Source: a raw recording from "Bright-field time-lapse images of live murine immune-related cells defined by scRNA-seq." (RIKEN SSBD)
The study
The depositors filmed single live mouse cells in bright field, then isolated each with an automated cell picker and profiled it by single-cell RNA sequencing, which gave its type. One set covers three cell lines (T cell, leukemia, hematopoietic progenitor), the other primary blood cells (CD4+ T, CD8+ T and B cells).

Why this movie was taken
It is one of many recordings in a collection pairing live images with sequencing-defined cell types, and was not chosen for any event. This cell was assigned to the leukemia line; the lines were apparently imaged as a mixture (inferred from the file name). Greyscale transmitted light, Nikon Ti2-E, 20x objective, one focal plane; brightness is optical contrast and depends on focus, with no reporter. 30 frames, 1 min apart, 0 to 29 min. The field is a 32 x 32 µm crop, enlarged 4x to 0.08 µm per pixel, with fixed contrast and no averaging. The crop appears re-centred on the cell in each frame, so travel across the dish cannot be read and neighbours or debris may shift. Any other cell is of unknown type. No treatment or stimulus is recorded; medium, temperature and substrate are unknown.

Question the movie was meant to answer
What do the shape, outline and internal texture of this cell look like over 29 min, and do they change?

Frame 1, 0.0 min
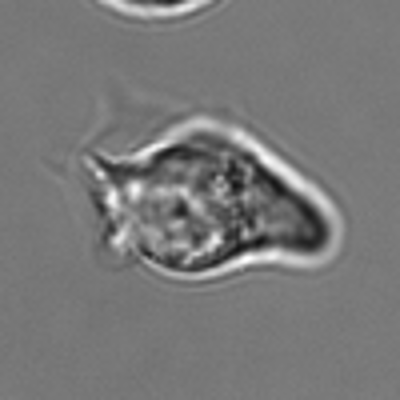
A single mouse leukemia-line cell is being filmed without label, so contrast comes from differences in refractive index and from focus. Like other blood-derived cells, it should have a large nucleus, a thin rim of cytoplasm holding mitochondria, vesicles and granules, and an actomyosin cortex under the membrane. In motile leukocytes generally, actin polymerisation pushes out a thin front while myosin contraction pulls in a stiffer rear, with microtubules and organelles often trailing behind the nucleus. No stimulus is recorded, so the movie tests how stable this cell's spontaneous shape and internal layout are over half an hour.

The cell is already polarised and probably attached: it is about 20 µm long and 12 µm wide, far from the sphere of a resting suspended cell. One end carries irregular ruffle-like folds, with very faint, thin veils or fibres reaching beyond them; the other tapers into a smooth, blunt, organelle-poor lobe. The rounded, mottled central region is probably the nucleus, and small granules cluster between it and the lobe. That arrangement would suit a ruffling front and a uropod-like rear, but the faint extensions could equally be retraction fibres left by a withdrawing edge, with the lobe as a leading pseudopod. A single frame cannot settle this. The continuous outline and absence of blebs give no sign of death.

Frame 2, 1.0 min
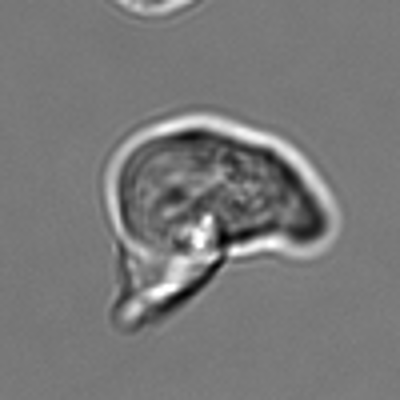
The cell has rebuilt its ruffling membrane within one minute while keeping most of its internal layout. The end that carried folds is now a smooth, rounded contour, and a sheet or folded flap extends about 6 µm from the adjoining flank, with a thick, high-contrast edge and a thin web back to the body. Such a large, thin projection suggests Arp2/3-driven actin assembly, as in leukocyte lamellipodia and veils generally. With one-minute sampling, it could be a new sheet or the old ruffles swept around and folded upward.

The earlier faint extensions have disappeared, which favours mobile membrane veils over anchored retraction fibres, although fibres can also detach. The blunt lobe persists, slightly shortened. Judged against the fixed texture of the dish, the cell has moved only about 1.4 µm, so this interval does not show whether the lobe leads or trails; a contractile, uropod-like region remains plausible. The probable nucleus, with a dark spot that may be a nucleolus, still lies opposite the lobe with granules between them, so the protrusion has moved around the cell without a full polarity reversal.

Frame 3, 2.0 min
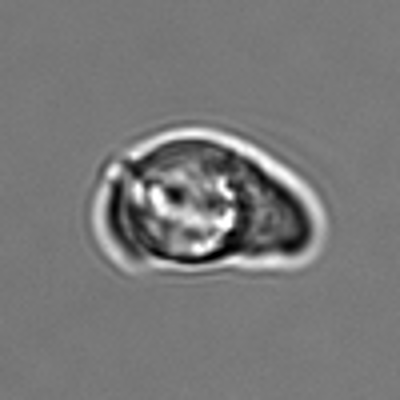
The cell has withdrawn or folded back its large flap within a minute and made a closer-fitting one, so its protrusions turn over faster than its body axis. The flank that carried the flap is now smooth. A crescent-shaped sheet hugs the rounded end opposite the blunt lobe, with a notch where one edge meets the body. This is probably renewed actin-driven membrane extension, or the old flap swept around and pressed against the cell.

The cell is also more compact, about 18 by 11 µm. The lobe remains but is broader and less hooked, with granular cytoplasm nearer its tip, as cortical contraction could produce. Against the dish texture the cell has shifted about 5–6 µm obliquely toward its lobe, so this step does not support the lobe as a trailing rear; a compact cell may also slip or be carried.

Strong patches now ring the rounded central region. They may be membrane folds lying over the nucleus, or vesicles around it; a focus shift could also heighten this texture, so I would not read it as nuclear reorganisation. The dark spot, a possible nucleolus, persists.

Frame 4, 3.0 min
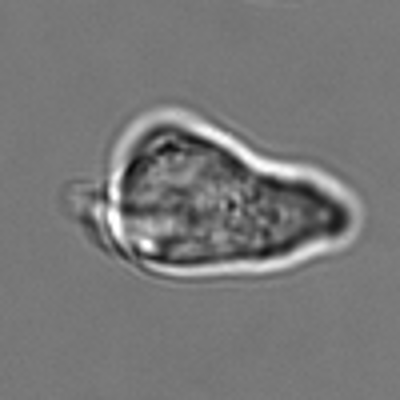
The cell has stretched back into a pear shape and advanced with its ruffling end in front. The body is now about 20 µm long, with a concave shoulder where the narrow lobe begins, and against the dish texture it has moved about 13 µm toward the broad end in this minute. Such a speed is in the range reported for neutrophils, which average roughly 8–18 µm/min in microfluidic channels (PMC10309577). The narrow lobe therefore trails here, and actomyosin tension around it could squeeze cytoplasm forward, as in a leukocyte uropod; re-lengthening still argues against the steady rear shortening I suggested earlier.

At the leading end, the crescent-shaped sheet has gone, leaving a faint, folded veil reaching about 3–4 µm beyond the body. Membrane activity stays concentrated at this end, probably through rapid actin turnover, though this veil could be a collapsing remnant.

The strong patches have mostly disappeared, favouring transient surface folds or focus over a nuclear change. The dark spot can no longer be followed, so its identification as a nucleolus is weakened. Fine granules, probably vesicles or mitochondria, now show between the broad end and the lobe, with some extending into it.

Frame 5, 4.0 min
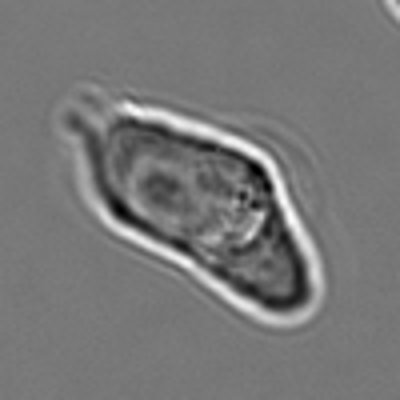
The cell has lengthened and swung its long axis by roughly 35–40° while advancing about 15 µm with its ruffling end in front. The body now measures about 24 by 11 µm, so the cortex is remodelling quickly without reversing polarity.

The ruffling pole has replaced its veil with two short, stubby folds or projections, probably actin-supported. The opposite lobe has broadened, with mostly clear cytoplasm inside it. Because the cell travels away from this lobe, widening is more likely a uropod-like rear relaxing after contraction than an advancing pseudopod.

Granules now gather at the base of the lobe beside a sharp, curved boundary, which may be a vesicle or membrane fold, or part of the nuclear edge. Near the ruffling end, a rounded region contains a broad dark spot, with a fainter one beside it. These fit a nucleus with nucleoli, so I gave too much weight to losing the spot at 3 min; overlying folds or focus could have hidden it. A nucleus ahead of the granules suits migrating T cells, whose microtubule-organising centre lies behind the nucleus (PMC2808253).

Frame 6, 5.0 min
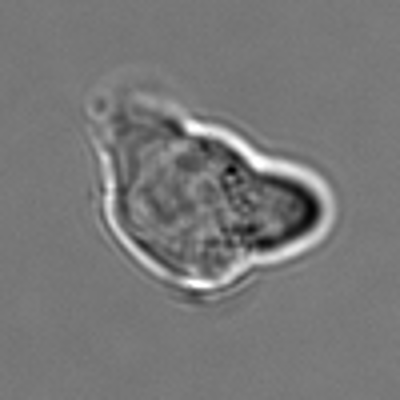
The cell has shortened and pinched off a distinct lobe while its opposite pole spreads into thin membrane, and it has lost the ground it had gained. Against the dish texture it lies about 22 µm back, on the lobe side, although ruffles and lobe keep their poles. One minute is enough for a quick turn and return, but a loosely attached cell could also have slipped or been carried by the medium; the movie cannot separate these, and the jump alone does not make the lobe a front.

The tapered end is now a rounded knob about 6–7 µm wide, bounded by indentations on both sides and swung toward one flank. A cortical actomyosin band at this waist could explain the shape and would suit a uropod-like rear, though a pressure-driven, bleb-like front would also be smooth and organelle-poor. Granules form a band across the waist, with few beyond it, so they may be held there by the constriction or by the nucleus. The sharp curved boundary has gone, making a transient fold or focus effect likelier than a stable vesicle.

At the ruffling pole, the two stubs have given way to a broad, low-contrast veil with a small knob at one corner, probably an actin-rich sheet and a curled fold. Several dim patches replace the broad dark spot, so nucleoli cannot be tracked reliably.

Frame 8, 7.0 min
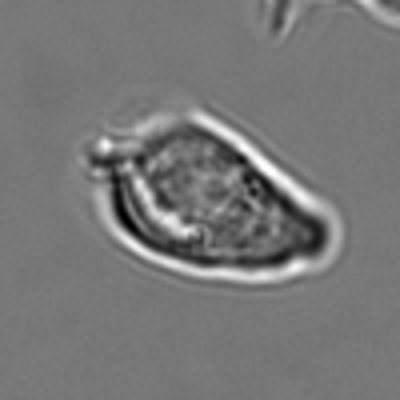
The cell has drawn in its pinched lobe and moved on with its ruffling pole in front. Against the dish texture it stayed in place to 6 min, then advanced about 13 µm by 7 min. The lobe narrowed first into a taper, with granules still lined across its base, then became a nub about 4 µm wide as the waist smoothed out. Narrowing while the cell moves away from the lobe fits a contracting, uropod-like rear. The band of granules has broken up, some now lying along one flank and others nearer the nub, so the granules were held at the waist only briefly, and a fixed contractile ring is unlikely.

At the leading pole, the veil thickened into a blunt flap, then gave way to a small knob, a faint veil and a smooth, organelle-poor crescent 2–3 µm wide along the adjoining flank. The crescent's sharp inner ridge suggests an actin-rich sheet folded against the body, as at 2 min, though a bleb-like bulge outside the older cortex is possible. A neighbouring cell seen at the edge of the field at 0, 1 and 4 min is in view again, without contact; this cell's own travel explains its return.

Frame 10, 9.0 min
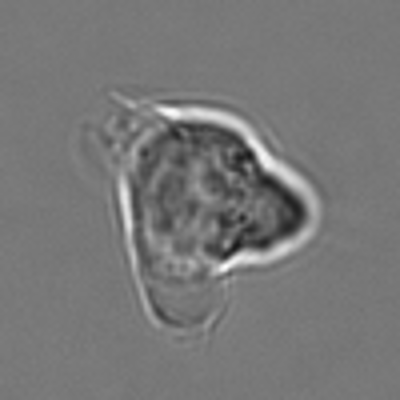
The cell has kept travelling ruffles-first, about 12 µm in each of these two minutes, and then opened a second protrusive site on its flank, giving it three projections instead of a simple front-to-rear axis. By 8 min it had stretched to about 24 µm and re-expanded its nub into a lobe roughly 7 µm wide, trailing behind the body; by 9 min the body had shortened and a clear, rounded extension, about 7 µm wide and 5 µm long, had appeared at a steep angle to the lobe. Its low edge contrast suggests a thin, probably actin-driven sheet that excludes organelles, though a bleb could look similar.

The lobe's return shows that its narrowing at 7 min was reversible, so a rear may contract and refill as the cell moves. Granules have regrouped across the lobe's base, suggesting recurrent confinement between the probable nucleus and the lobe, without requiring a fixed ring. The leading pole, its crescent now gone, still carries a folded veil and a thin spike, which may be a fold edge or a retraction fibre.

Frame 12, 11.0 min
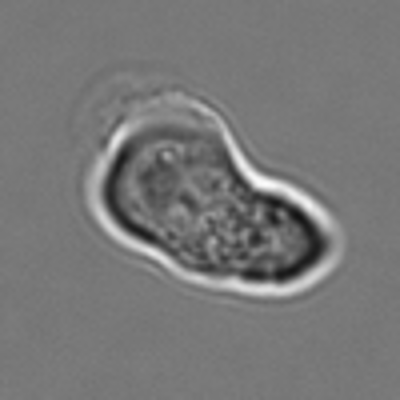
The cell has withdrawn its second protrusion, returned to a single axis and resumed its advance, so that flank extension lasted only a minute or two. It moved only about 2 µm between 9 and 10 min, when both the extension and the distinct lobe merged into a smooth, egg-shaped body about 18 µm long, probably through cortical contraction. A blurred veil, perhaps lifted out of focus, remained at the ruffling pole. By 11 min it had advanced about 11 µm with that pole in front, stretched to about 22 µm and formed a broad lobe again, with a deep shoulder on one flank. The pause and restart suit competition between fronts: in neutrophils, protrusion raises membrane tension, which inhibits actin assembly elsewhere and prevents secondary fronts (PMC4900667).

The ruffling pole now carries a clear crescent about 3 µm wide with a fainter veil beyond it, probably renewed actin-supported sheets. Granules gathered in the opposite end at 10 min and now extend well into the lobe, so they are not held at its base as I suggested. A granule-rich lobe trailing the ruffles favours a uropod-like rear.

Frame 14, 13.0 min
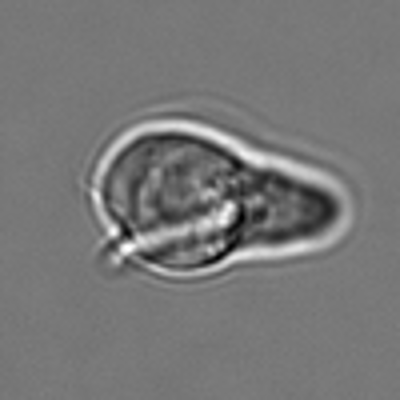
The cell has rapidly reorganised the membrane at its leading, ruffling pole, apparently folding some of it back over the body. It stayed in place to 12 min, when the crescent had given way to a stubby projection about 4 µm long with a faint veil beside it. By 13 min it had advanced about 9 µm and both had gone, leaving a small knob joined to a sharp ridge that crosses the body for about 9 µm to the lobe's base. An actin-supported flap swept back across the cell surface would explain this connection, although a deep surface furrow is possible. Ruffles can enclose fluid by macropinocytosis, but no closure is visible here.

The trailing lobe narrowed into a cone while the body rounded up, probably under cortical tension. A ring-like structure, perhaps a vesicle, appeared in the lobe at 12 min; a dark spot near the base may be the same structure. Granules again lie mostly at the base, so their entry at 11 min was temporary; the direction of travel is better evidence for a rear than their position.

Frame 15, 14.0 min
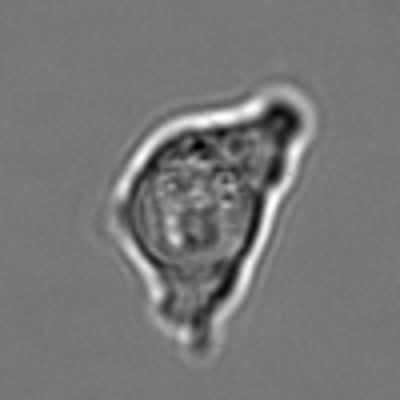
The cell has turned sharply, swinging its long axis by roughly 70–75°, and drawn itself out at both ends, now about 22 µm long. Against the dish texture it has shifted about 22 µm obliquely, back and to one side of its former path. A turn within the minute fits the new axis, but so large a step could include slipping or being carried.

The probable lobe, which swung by about 50°, has narrowed from a broad cone to a knob about 3 µm wide with a shoulder behind it, while the opposite pole tapers into a roughly 6 µm extension ending in stubby folds. Straight to slightly concave flanks, plus a small corner on one side, suggest cortical tension between a few adhesive points, although small actin-driven protrusions could also make the corners.

The long ridge has gone, leaving at most a short streak over the central region. Such rapid loss favours a transient membrane fold over a lasting furrow. Ring-like bodies, probably vesicles, lie near the lobe's base and among granules spread over the adjacent half of the body. One may be the structure seen at 12–13 min; others could be new macropinosomes, but no uptake was captured.

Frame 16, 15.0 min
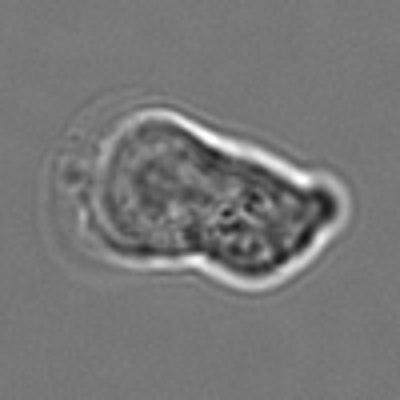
The cell has replaced its narrow, folded extension with the broadest, thinnest sheet seen so far. A faint fan now reaches about 4 µm beyond the rounded end opposite the knob, with small folds and a dark spot inside it. Its internal structure argues against a purely optical halo. Actin assembly along a wide edge could spread membrane this way, as in leukocyte lamellipodia generally. The cell moved about 8 µm along the line of the old extension before or while the fan opened to one side, so the new sheet marks a turn: the extension may have swung around and unfolded, or the small flank corner may have opened into a new sheet.

The body, now about 20 µm long, has swung back by about 75° while keeping its small knob. The mottled probable nucleus lies next to the fan, and granules and ring-like probable vesicles cluster between it and the knob, in a bulge set off by a notch in one flank. Local cortical tension may make that notch. This is the layout of a migrating leukocyte, with a spreading front, the nucleus behind it and organelles toward a uropod-like rear; in migrating T cells endo-lysosomes gather there (PMC13503823).

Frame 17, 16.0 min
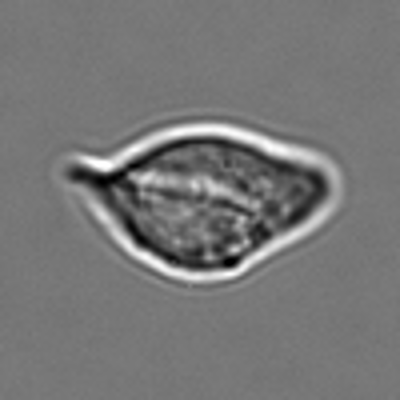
The cell has collapsed its broad fan within a minute, gathering that pole into a beak about 3 µm long. A ridge runs from near the beak's base across the body for about 10 µm, repeating the knob-and-ridge arrangement seen at 13 min. This recurrence strengthens the idea that a thin actin-supported sheet loses its hold, then folds back over the cell and bunches at one point. A surface furrow or a crease over the nucleus could look similar, and no fluid-filled cup is visible.

The body is now lemon-shaped and about 12 µm wide, with a strong, continuous edge where the fan had been, so the cortex has probably pulled this pole into a thicker, rounder form. The opposite knob has merged into a broad taper and the flank notch has smoothed out. Granules remain near the taper's base, packed mainly along one flank, but the ring-like probable vesicles cannot be followed. The fan's short life does not count against its being a front: in neutrophil-like HL-60 cells, leading sheets last about 60 seconds (PMC5614560). How far the cell moved in this minute cannot be read.

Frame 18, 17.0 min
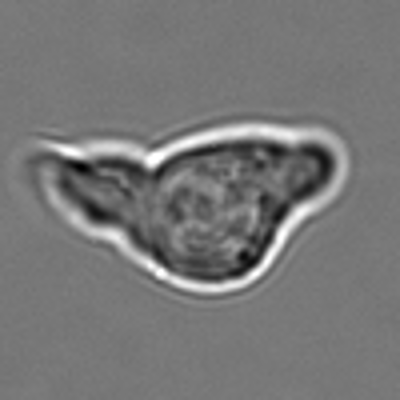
The cell has expanded its beak into a broad lobe about 8 µm long and 5 µm wide and moved about 12 µm in that direction, so this lobe is a leading pseudopod. The long ridge has gone, leaving a short crease inside the new lobe and a thin spike at its tip. As from 13 to 14 min, gathered membrane may have unfolded into the extension; but this pole renews itself almost every minute, with or without a ridge before it, so the sequence is only weak support for a membrane reserve. Actin assembly probably drives the lobe, which has a stronger edge than the fan at 15 min, so cytoplasm pushed in by cortical contraction may also contribute.

A sharp notch marks the lobe's base, where the rounded, probable nucleus begins; its outline and several dark patches, possibly nucleoli, are visible again. That makes a nuclear crease an unlikely source of the ridge. The trailing taper has pinched back into a clear knob about 4 µm wide, with granules still mainly between it and the nucleus, so the underlying polarity has outlasted another collapse.

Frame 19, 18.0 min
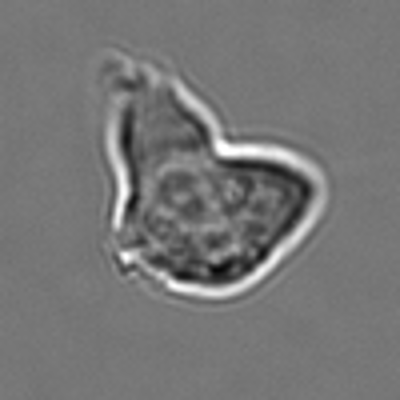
The cell has kept its leading lobe for a second minute, advanced about 14 µm along the direction in which the lobe pointed, and then bent itself around it. The lobe, still about 8 µm long, has swung steeply relative to the body, and its base has widened to about 7 µm. The notch at its base remains, so this is probably the same extension being filled and reoriented. Its interior is clear and the crease has gone, as expected if folded membrane has opened out, while small folds at its tip suggest that actin-driven ruffling continues there.

The trailing knob has broadened into a blunt corner, probably because local cortical tension relaxed, leaving a bent shape rather than a straight front-to-rear axis. A third corner carries a new, tightly folded nub about 1–2 µm across, either a small ruffle or an adhesive point under tension.

Dark granules and ring-like bodies, perhaps vesicles, occupy the body away from the lobe and line one flank. The probable nucleus is harder to outline, so its shape cannot be judged. Organelle exclusion from the lobe persists, although the knob does not.

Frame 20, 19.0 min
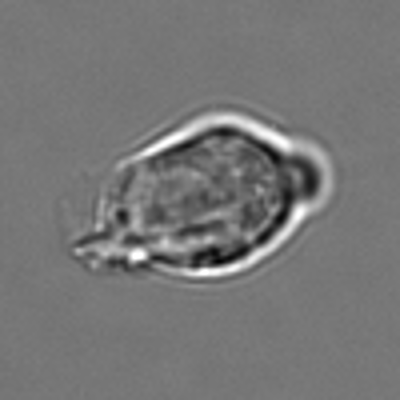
The cell has withdrawn its large clear lobe within a minute and returned to a single axis, about 21 µm long, and its advance stalled while it did so: it shifted only 2–3 µm, after about 14 µm in the minute before. The folded nub at its third corner is now a crumpled projection about 5–6 µm long, with a very faint veil beside it. The nub was therefore more likely a small ruffle than a fixed adhesive point. Either it outcompeted the lobe for actin assembly and membrane, or the lobe swung round and collapsed onto it; the stall fits a cell switching between fronts. A short streak crossing the body from this side fits folded membrane, as at 13 and 16 min, but is fainter and shorter.

At the opposite pole, the blunt corner has become a smooth, rounded knob about 5 µm wide and 3 µm long, pinched at its base. Cortical contraction could squeeze cytoplasm into a uropod-like knob there, although its sharp neck and lack of granules also suit a bleb. Dark granules still line the same flank, while the probable nucleus, only vaguely outlined, lies centrally. Front-like activity thus shifts between neighbouring sites faster than the organelles rearrange.

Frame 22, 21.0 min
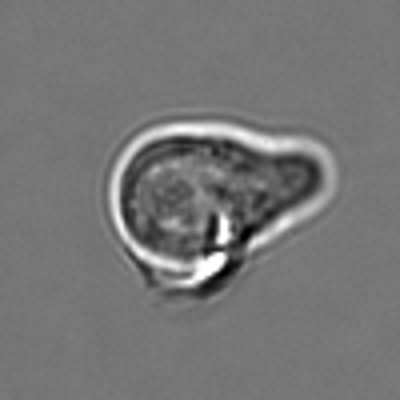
The cell has advanced again, about 11–12 µm by 20 min on the side of its crumpled projection and a further 5 µm by 21 min, while collapsing that projection and sweeping the membrane along its flank toward the base of the trailing lobe. At 20 min only a small knob remained, with a ridge about 11 µm long crossing the body and enclosing a crescent-shaped pocket against the flank. This third knob-and-ridge episode strengthens the collapsed-flap reading. By 21 min the ridge had shortened to a strong streak running into a thick fold that stands 2–3 µm off the flank, probably an actin-supported sheet lifting again. A travelling actin wave could carry the ruffle round, although the whole cell could also have rolled. The pocket could be an open cup, but no sealed vesicle is visible.

The small knob swelled into a lobe about 8 µm long by 20 min, then narrowed and shortened, with granules entering its base. In a cell moving away from it, this fits cytoplasm left in a rear, then drawn forward through the waist under cortical tension. The vacated pole is now smooth, and the rounded probable nucleus lies beside it.

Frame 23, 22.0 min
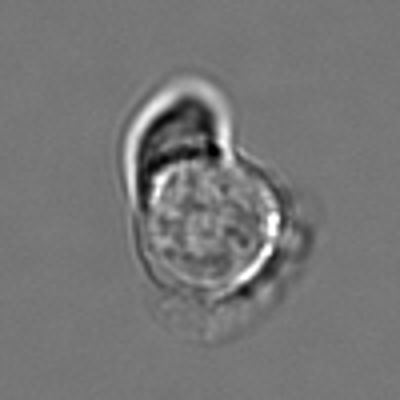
The cell has reoriented abruptly, opening its thick flank fold into a broad, thin fan while shifting about 20 µm in the reverse of its former direction. The fan reaches about 4 µm beyond the body, curves around the rounded end and one flank, and contains small folds. The displacement is toward the flank that carries the fan, so a rapid turn with a new front is possible; the step is faster than the ruffle-first advances seen so far, so slipping or being carried may have contributed. The bright streak and thick fold have gone, so gathered membrane probably unfolded as actin assembled along a wide edge. No sealed vesicle is evident where the pocket lay.

The body has shortened to about 17 µm. Its smooth lobe, about 6–7 µm wide, now points at a steep angle to its previous direction; the cell may have rolled or pivoted, or replaced one lobe with another. A sharp, curved boundary separates the lobe from a mottled, granular round region about 10 µm across. Granules have left the lobe's base, so cytoplasm squeezed past a constriction or nucleus is plausible, but a bleb or a lobe lifted out of focus could look similar. The nucleus cannot be separated from the overlying granules.

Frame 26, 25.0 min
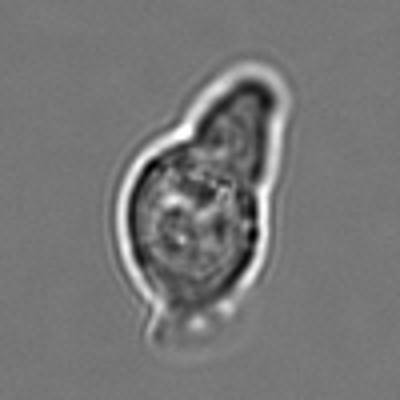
The cell has kept its lobe-to-ruffle polarity for three minutes, swinging by about 30°, and advanced about 17 µm with its ruffling end in front while repeatedly rebuilding the membrane there. By 23 min it had stretched to about 24 µm and reduced the broad fan to a small veil. At 24 min it spread a wide, flattened skirt about 16 µm across, with a thin spike at one corner and a stubby fold at another. In the next minute it moved about 11 µm of that distance, in the direction of the skirt, and drew it in, leaving an egg-shaped body and a 3–4 µm veil. Actin-driven spreading followed by cortical contraction probably explains this cycle, and the skirt's spread just before the fastest step suits a working leading edge.

The lobe tapered, then pinched to about 7 µm wide at its base. Granular cytoplasm entered it by 23 min as the sharp boundary vanished, so the separation at 22 min was transient; a refilling bleb or a change in focus could explain it. The lobe trails throughout, as a uropod would.

Dark patches at 24 and 25 min may be nucleoli, although the bright curved bands now beside them could be overlying folds.

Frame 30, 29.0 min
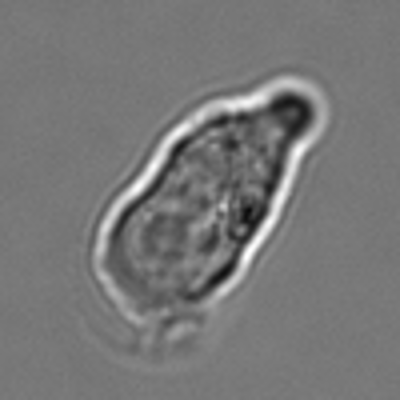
The cell has kept its polarity for about seven minutes, narrowing its trailing lobe while renewing membrane at the leading pole. It advanced about 10 and then 9 µm with the ruffles in front by 27 min; after that the steady advance stopped, with a probable slip back toward the lobe by 28 min and little movement afterwards. By 26 min the waist had opened into a broad taper; this then slimmed to a knob about 4 µm wide by 29 min, with the body broadening behind it. Cortical contraction probably returned cytoplasm to the body, as in a uropod, though earlier narrowing reversed.

The ruffling pole changed faster: its veil shrank to two stubs, then a small fold, before a veil reopened into a folded fan reaching about 4 µm, probably through renewed actin assembly.

A rounded region with two dark patches is visible near the ruffles from 27 to 29 min, strengthening the nucleus and nucleoli reading. The bright bands of 25 min have largely gone, so folds or focus probably made them. Granules and ring-like probable vesicles remain between this region and the knob, many along one flank. Over 29 min, then, shape and membrane changed every minute, while the broad internal order usually recovered, with no sign of death or division.

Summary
This leukemia-line cell migrated quickly, usually with its ruffling pole in front and its smooth lobe behind, while rebuilding its surface every minute. The crop is re-centred, but the fixed texture of the dish shows displacement in 28 of 29 intervals, averaging about 9 µm/min; of 21 steps over 3 µm, 16 went toward the ruffles. Steady advances ran from 6 to 13, 16 to 21 (with a stall at 18–19) and 22 to 27 min. The cell jumped about 20–22 µm toward or obliquely toward the lobe at 4–5, 13–14 and 21–22 min; the last two came with a change of axis, and turning cannot be separated from slipping or being carried. At the front, thin sheets, probably built by actin assembly, spread and collapsed within a minute or two: a flap at 1 min, fans at 15 and 22 min, a skirt at 24 min and a folded fan at 29 min. Neutrophil-like HL-60 cells also lead with free-standing sheets lasting about 60 seconds (PMC5614560). Collapse at 13, 16 and 20 min left a knob joined to a ridge across the body, probably folded membrane. A side protrusion at 9 min and the loss of a large leading lobe after 18 min each came with a pause, so fronts may compete, as membrane tension enforces in neutrophils (PMC4900667). The lobe pinched, widened and narrowed, probably as cortical actomyosin tension moved cytoplasm through its base. Granules mostly lay between the probable nucleus and the lobe. Travel and organelle order together make the lobe a probable uropod.

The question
The movie answers the question clearly for shape and outline, and partly for internal texture. The cell is elongated and polarised, about 17–25 µm long, with a smooth trailing lobe opposite irregular folds or veils (0, 5 and 29 min). Its outline changes every minute, from a drawn-out body at 14 min to a bent one at 18 min, but stays continuous, with no sign of death or division. Inside, a mottled rounded region, probably the nucleus, usually lies nearer the ruffles, with granules and ring-like bodies toward the lobe. Their arrangement shifts, but surface folds and focus alter the texture too, so nucleoli and single vesicles cannot be followed reliably. One cell cannot show what is typical of this line: a second leukemia-line cell also ruffles and moves ahead of a thin tail, but a third stays round and still.

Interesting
1. Collapsed sheets may serve as a membrane reserve. Knob-and-ridge forms at 13, 16 and 20 min preceded new extensions, but this pole renews itself almost every minute anyway, so the order is weak evidence. I am moderately confident that they are folds, and have low confidence that their membrane is reused. Fast volumetric imaging of labelled membrane and F-actin, with Arp2/3 inhibition, would test this.

2. The ruffles may take up fluid by macropinocytosis. A crescent-shaped pocket appeared at 20 min, and ring-like bodies at 12, 14 and 29 min, but no closure was seen, so confidence is low. Fluorescent dextran uptake, with and without a macropinocytosis inhibitor such as EIPA, would test it.

3. The lobe is probably a contractile uropod, yet the cell sometimes jumps lobe-ward farther in a minute than it ever advances. Confidence is fairly high that the lobe usually trails, moderate for cortical tension, and low for the cause of the jumps. Uncropped imaging every few seconds with beads in the medium would separate turning from drift; labelled myosin II and ERM proteins, plus ROCK or myosin inhibition, would test the mechanism.

